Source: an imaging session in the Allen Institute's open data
# In deep visual cortex, a flick of the eye rivals a new picture

A mouse has been trained to lick when a flashing picture is replaced by another. The deep excitatory neurons of its primary visual cortex seem to offer a simple cue: they answer a new picture about 1.4 times as strongly as the repeat before it. But in the hour described here, the animal's own state moved those responses further than the task did. An unchanged picture drew nearly three times as large a response during the fastest widening of the pupil as during its fastest shrinking. A rapid eye movement added a further boost, comparable to that from a real change.

The strength of the response was therefore a poor guide to what had happened on the screen. The identity of the responding cells was a much better guide, and it stayed so while the mouse let 216 of 246 changes pass. Between the flashes, a second group of neurons took over and supplied a third of all the activity detected.

## The circuit and the experiment

Primary visual cortex receives signals from the eye by way of the thalamus. Its excitatory neurons each respond to particular features in a small part of the visual field, under the control of local inhibitory cells and of arousal signals from the brainstem and forebrain. The 185 excitatory cells followed here lay 375 micrometres down, nominally the upper part of layer 5, which sends output to other cortical areas and to structures below the cortex.

The cells made GCaMP6f, a protein that brightens when firing lets calcium in, and were imaged 31 times a second. Below, a "response" is the brightening caused by a flash, after removing the glow of surrounding fibres. "Activity" means the summed size of discrete calcium events, a measure that favours bursts and tends to give larger ratios.

The mouse, a 129-day-old male in the Allen Institute's Visual Behavior project, was head-fixed on a running disc. One of eight natural pictures appeared for 250 milliseconds, followed by 500 milliseconds of grey, and repeated until another replaced it. Licking just after a change earned water, and licking early postponed the change. About 4% of flashes were omitted. The pictures were familiar from 15 earlier sessions. Five minutes of grey screen came before and after the task, and a short film ended the session.

All measurements come from this one session in one mouse. Published work is named where it is used, and the mechanisms are interpretations.

## Each picture recruits a small set of cells

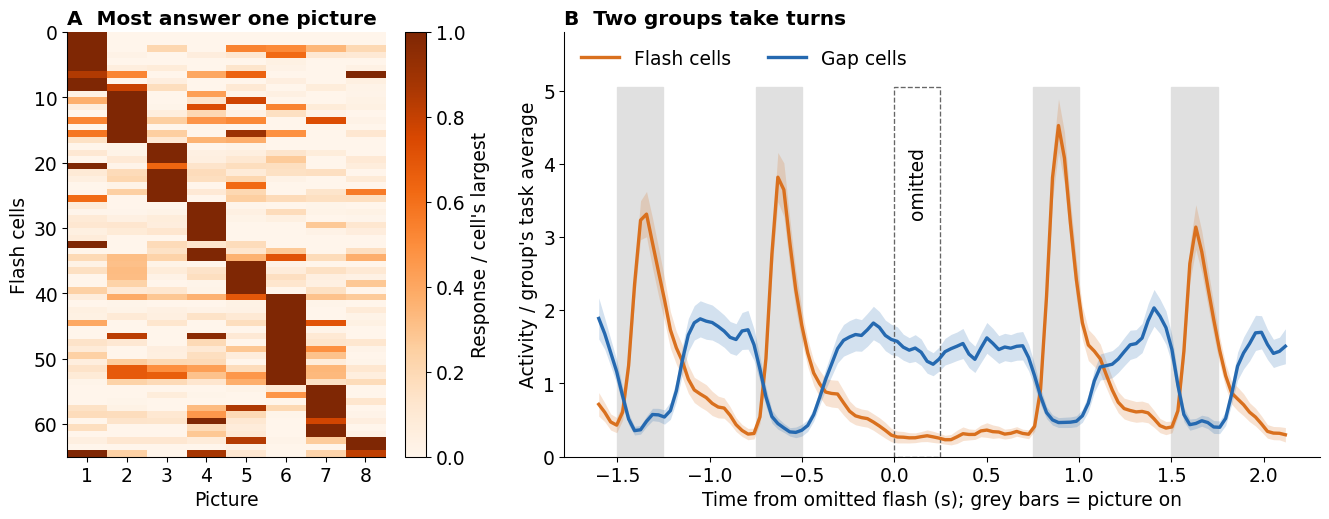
Sixty-five cells (35%) reliably brightened by at least 2% to one or more pictures. These "flash cells" were very selective (panel A). Forty-eight of them reached that level for just one of the eight pictures, and a typical cell's second-best picture drew only 27% of its best response. Each picture recruited between 4 and 20 cells. Their combined activity began to rise about 80 milliseconds after the picture appeared and peaked at 110 to 150 milliseconds.

The boundary of this group is soft: 118 cells pass a 1% threshold and only 28 pass 5%, and the count doubles if most of the surrounding glow is left in. Even so, the population's pattern on a single flash identified the picture 87% of the time on held-out trials, where guessing gives 12.5%.

Such sparseness is usual for natural images in mouse visual cortex. It probably arises because a cell fires only when the right feature falls in its receptive field, the patch of the scene it watches. Some of the quiet cells probably just lacked a suitable picture. Of the 95 that belonged to neither group described here, 26 responded repeatably to the closing film.

## A second group fires in the gaps

Twenty-seven cells (15%) were more active during the grey interval than during the picture. These "gap cells" produced 35% of all activity in the task, close to the 43% from the much larger flash group, with six busy cells supplying over half of their share. Only two cells met both definitions. The groups were intermingled and had cell bodies of similar size.

They took turns (panel B above). Within about 100 milliseconds of a picture's onset, gap-cell activity fell to roughly a quarter of its previous level. It recovered about 100 milliseconds after the picture vanished. Compared with their activity on a steady grey screen, these cells were about half as active during pictures and about twice as active between them. Glow from surrounding fibres cannot explain this, because that glow rose with each picture.

When a flash was omitted, the group carried on, at 85 to 100% of its usual between-flash level, until the next picture shut it off. A few cells kept climbing and a few faded, but there was no population burst at the moment the picture was due. Electrical recordings in this task likewise found that visual cortical firing runs on through omissions without a distinct response (Nitzan and Buzsáki, 2025).

The gaps also held a faint trace of the picture. Fourteen gap cells fired more after some pictures than after others. The group's activity identified the preceding picture in 21% of gaps, against at most 15% with shuffled labels, and still did so in 20% of omissions about a second after the picture had gone.

A likely mechanism is that each picture recruits inhibition, which silences these cells, and that they rebound when it lifts. Some may instead be driven by the picture's disappearance. Inhibition was not measured, and nothing here shows that the mouse used the trace as a memory.

## Responses swell and shrink with the pupil

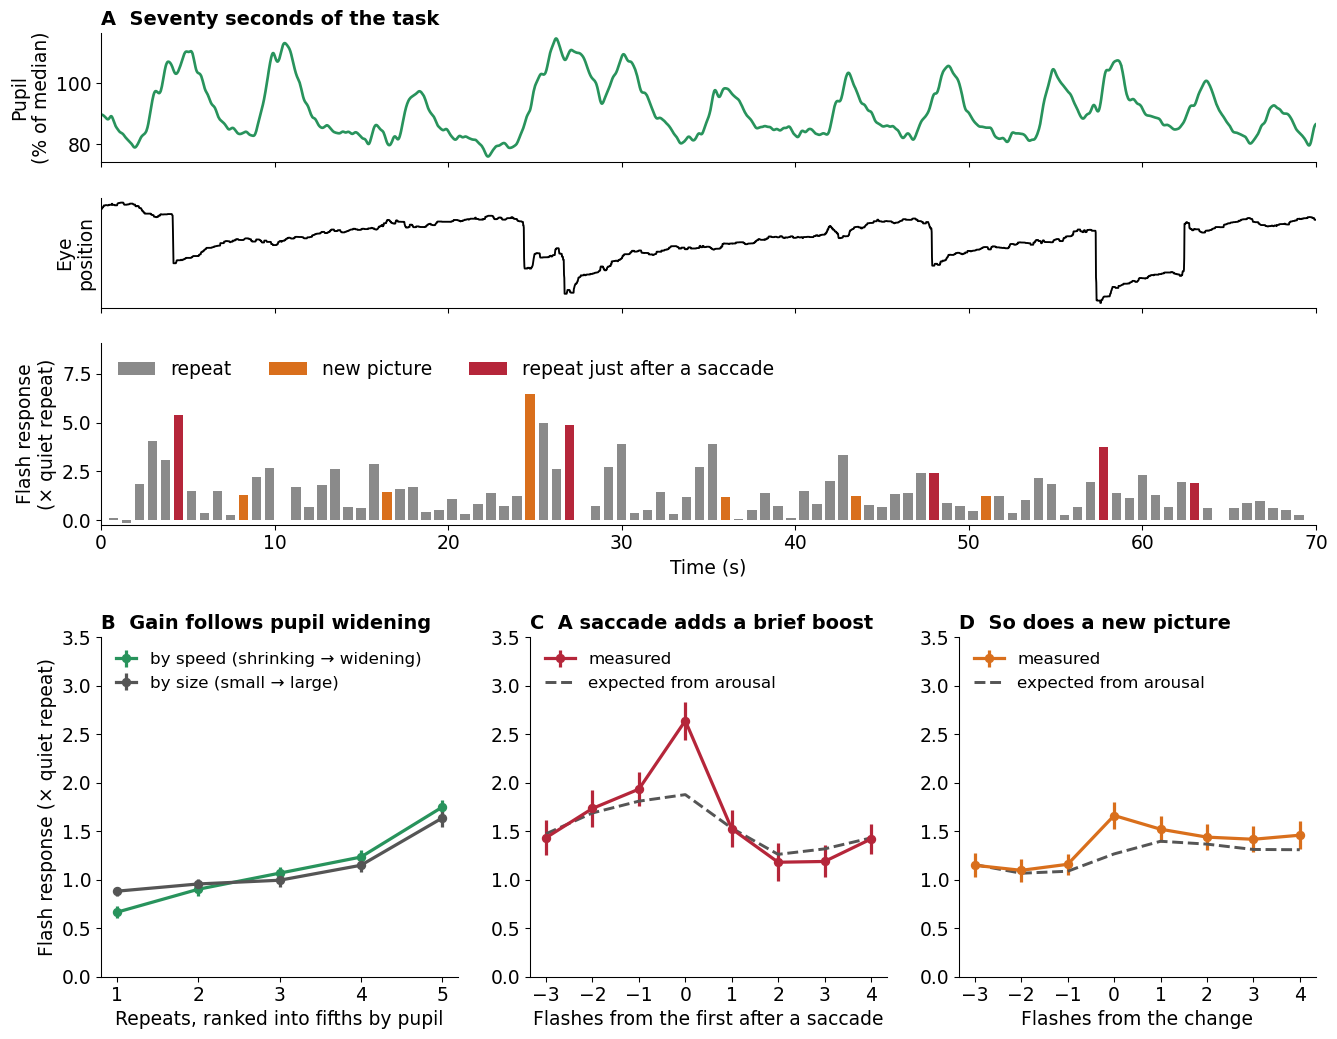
For long stretches the mouse sat in place while its pupil widened and narrowed every four to five seconds, often with a fidget or a lick. The flash cells rose and fell with this cycle. In panel A, each bar is the summed response of the cells tuned to the picture on the screen. The unit, used from here on, is the response to a "quiet repeat": a picture already shown at least four times running, with no locomotion, licking or rapid eye movement nearby. This is a low baseline, and the average repeat drew about 1.2.

Across some 2,800 repeated flashes without running or rapid eye movements, the response averaged 0.67 in the fifth with the fastest pupil constriction and 1.75 in the fifth with the fastest dilation (panel B). Average pupil size was the same in those two sets, so the amount of light entering the eye is not the explanation. Dilation speed correlated with the response at 0.51, whereas pupil size managed 0.23 and time-shifted pupil records never exceeded 0.07.

The effect was nearly universal, with 64 of the 65 flash cells responding more during dilation. It acted mainly as a gain, amplifying existing responses. Cells tuned to the current picture went from 3.5% to 10.3% brightening, while the rest went from zero to 0.5%. The picture could be identified from 59% of flashes during fast constriction and 97% during fast dilation. Gap cells followed the same cycle, with 3.6 times as much activity during dilation.

Body movement explains only part of this. The correlation was still 0.39 when the disc was motionless, the brain steady and the tongue idle, although whisking and other face movements were not measured. Nor is the pupil merely reacting to a strong visual response, because its speed just before the flash already predicted the response, with a correlation of 0.35.

Reimer and colleagues (2016) showed that noradrenaline-releasing axons in mouse cortex track the speed of dilation and lead pupil size by about a second, while acetylcholine axons track sustained dilation. Here, too, the response was best related to pupil size about a second later. Pulses of noradrenaline are therefore a reasonable guess for the cause. They could act in cortex or on its thalamic input, and this recording cannot say which.

## A saccade makes an old picture look strong again

The eye traced a sawtooth (panel A above). It made 236 saccades, or rapid jumps, during the hour. Of the 211 made while the mouse was not running, 191 went in the same horizontal direction, typically by a seventh of the pupil's width. The eye then crept back with a time constant of 10 to 15 seconds.

On about 130 occasions a saccade fell in the grey gap before a repeated picture. The next response averaged 2.6 (95% interval 2.4 to 2.8), well above the 1.7 evoked by a real change. It exceeded a quiet repeat for all eight pictures and in 60 of the 65 flash cells. The boost was brief: the following flash gave 1.5, and the one after that was back at 1.2 (panel C).

Saccades came during arousal, however, and responses were already climbing before the eye moved. Pupil, licking and body movement alone predicted a response of 1.9, so arousal accounts for a little over half of the boost. Changes came in calmer moments, when the same signs predicted only 1.3 (panel D). A saccade thus raised the response to about 1.4 times the level expected from arousal, and a new picture to about 1.3 times. In the activity of all 185 cells the order was reversed, at 2.0 and 2.4 times, so neither clearly wins. The new eye position cannot explain most of the saccade's own effect, because the eye stayed displaced long after the boost had gone.

Two mechanisms are plausible. The saccade may move the picture onto retinal and thalamic inputs that have not been tired by repetition, so that an old picture is locally new. Alternatively, a signal accompanying the movement may excite the cortex directly. Mouse visual cortex is known to receive a direction-specific saccade signal from the pulvinar, a higher thalamic nucleus (Miura and Scanziani, 2022), and deep excitatory cells tend to be more saccade-responsive than superficial ones (King and colleagues, 2023).

Saccades in the rare, opposite direction should also refresh the picture, yet they were followed by no more than arousal predicted. There were only about a dozen, and they turned the eye to the side where many cells responded less anyway, so they cannot decide between the two ideas.

## The cells registered changes that the mouse did not report

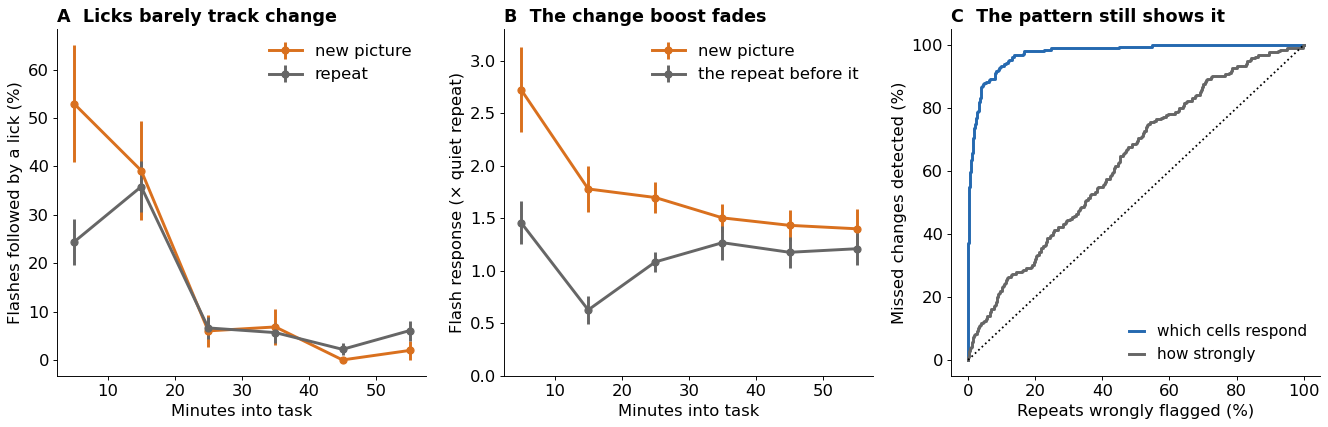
The mouse performed poorly. It earned 30 of 246 possible rewards, 23 of them in the first 20 minutes, and aborted 336 trials by licking early. Early on it licked about every four seconds, much the same rhythm as its pupil. In the first ten minutes it licked after 53% of changes and 24% of comparable repeats (panel A). Over the whole hour, leaving aside licks too early to be reactions, it licked after changes little more often than timing alone would predict: 25 times, against 21 expected. It seems to have detected some changes at first, then mostly guessed, and then largely given up.

The flash cells showed the familiar signature of adaptation. Their response rose from about 1.2 to 1.7 at a new picture, and by the next flash was back near the level expected from arousal. An omission, which gives the pathway extra rest, raised the next response to about 1.6. This fits the proposal that synapses weakened by recent use serve as the short-term memory in this task (Hu and colleagues, 2021). Missed changes with no licking nearby still evoked 1.58. During the first 20 minutes, when both outcomes were common, hits and misses evoked indistinguishable responses, though many hits were probably lucky guesses.

The boost shrank through the hour (panel B). A change evoked 2.2 times the preceding response in the first 20 minutes, 1.4 times in the next 20 and 1.2 times in the last. The early figure is inflated, because changes came only after a pause in licking, and the preceding flash then tended to catch the pupil shrinking. Against repeats that arrived in the same state, the decline was milder, from about 1.5 to 1.2. Fading engagement could cause it, and so could slow habituation to all eight pictures. The two cannot be separated here.

With so small a boost riding on such large swings in gain, response strength was a poor detector of change (panel C). A threshold that wrongly flagged 5% of repeats caught only about 13% of the missed changes, or about a quarter if it used the activity of all the cells. Comparing which cells responded with the pattern over the previous three flashes caught up to 88% at the same error rate, depending on how the patterns were compared. That comparison also told changes from saccades almost perfectly, since a saccade amplifies the cells already responding and a change recruits different ones.

The information the mouse needed was therefore present in this small patch of cortex. Its failure probably lay in motivation or in how later circuits used the signal. A circuit that listened only for a surge of activity would be misled by the animal's own eyes and arousal. There was no clear sign that saccades fooled this mouse into licking, but it was hardly licking to real changes either.

## Running lifts many cells and silences very few

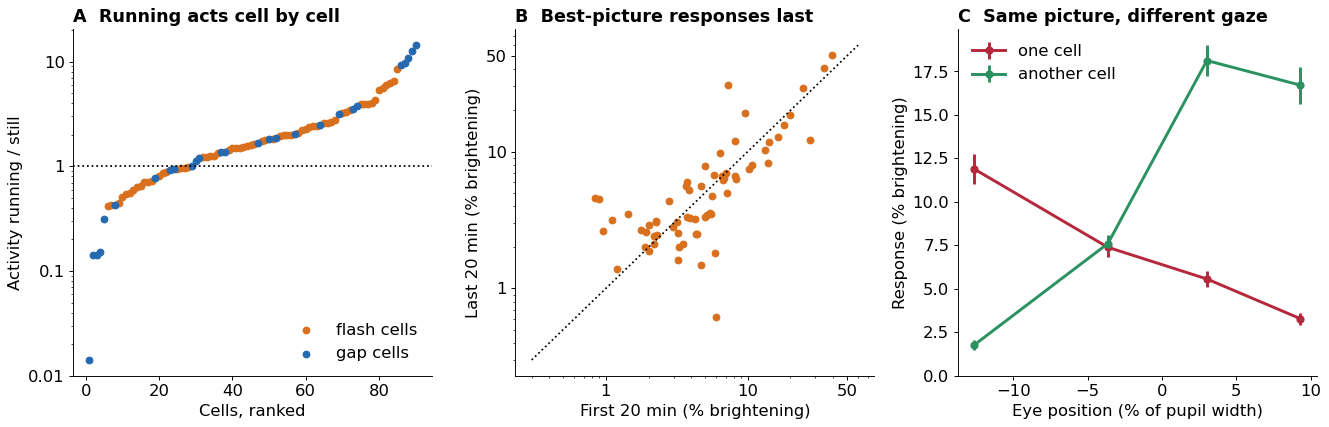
The mouse ran faster than 5 centimetres a second during only 6% of the task, mostly in five bouts. Population activity rose in every bout, by a factor of 1.9 to 3.9, and by 2.5 overall for the same pictures. Thirty-nine cells increased and two decreased by both calcium measures, judged against time-shifted running records.

The average hides a wide spread (panel A). Among the 90 flash and gap cells, the median increase was 1.6-fold, but 34 more than doubled their activity. Nine lost more than half, although with so little running about as many would do so by chance. Ten cells supplied 60% of the whole population's increase. Gap cells occupied both extremes of the 90: the five most enhanced belonged to that group, as did the most suppressed. One was 8 to 18 times more active in each of the five bouts. Another, among the busiest cells at rest, fell to 4% of its resting activity or less in every bout. Gap cells' running effects early in the session predicted those late in the session, with a correlation of 0.67.

Running is known to recruit several classes of inhibitory neuron in visual cortex, in ways that depend on the visual context (Pakan and colleagues, 2016). Different mixtures of extra excitation and inhibition could explain the spread, and the gap cells may comprise more than one cell type. Running also came with a very wide pupil and often a shifted gaze, so these effects belong to the whole running state.

## Preferences hold, but gaze matters

Beneath these fluctuations, the cells largely kept their preferences. Forty-seven of the 65 flash cells had the same best picture in the first and last 20 minutes, as did 23 of the 28 strongest. Interleaved trials from the same periods agreed for 55 of 65, so roughly half of the apparent switching is measurement noise, and some modest drift remains. The median cell's response to its best picture ended at 96% of its starting size, and only 11 cells changed more than twofold (panel B). Patterns from the first 20 minutes identified 84% of the flashes in the last 20.

Some of what looks like unreliability comes from the wandering eye. In 27 of the 65 cells, the response depended on horizontal eye position after allowing for pupil, movement and elapsed time. Panel C shows a pair, chosen for their contrast, that preferred the same picture. Across the eye's ordinary range, one cell's response fell from 12% to 3% while the other's rose from 2% to 17%. A shared gain cannot do that. The probable cause is that the eye slides a feature out of one receptive field and into another. Yet 24 of the 27 cells favoured the side to which saccades carried the eye, a bias that receptive fields alone do not obviously predict and that remains unexplained.

In this mouse, then, the picture largely determined which deep cells fired, with gaze adjusting the balance among them. How hard they fired depended at least as much on what the animal had been doing in the last second as on whether the picture was new.

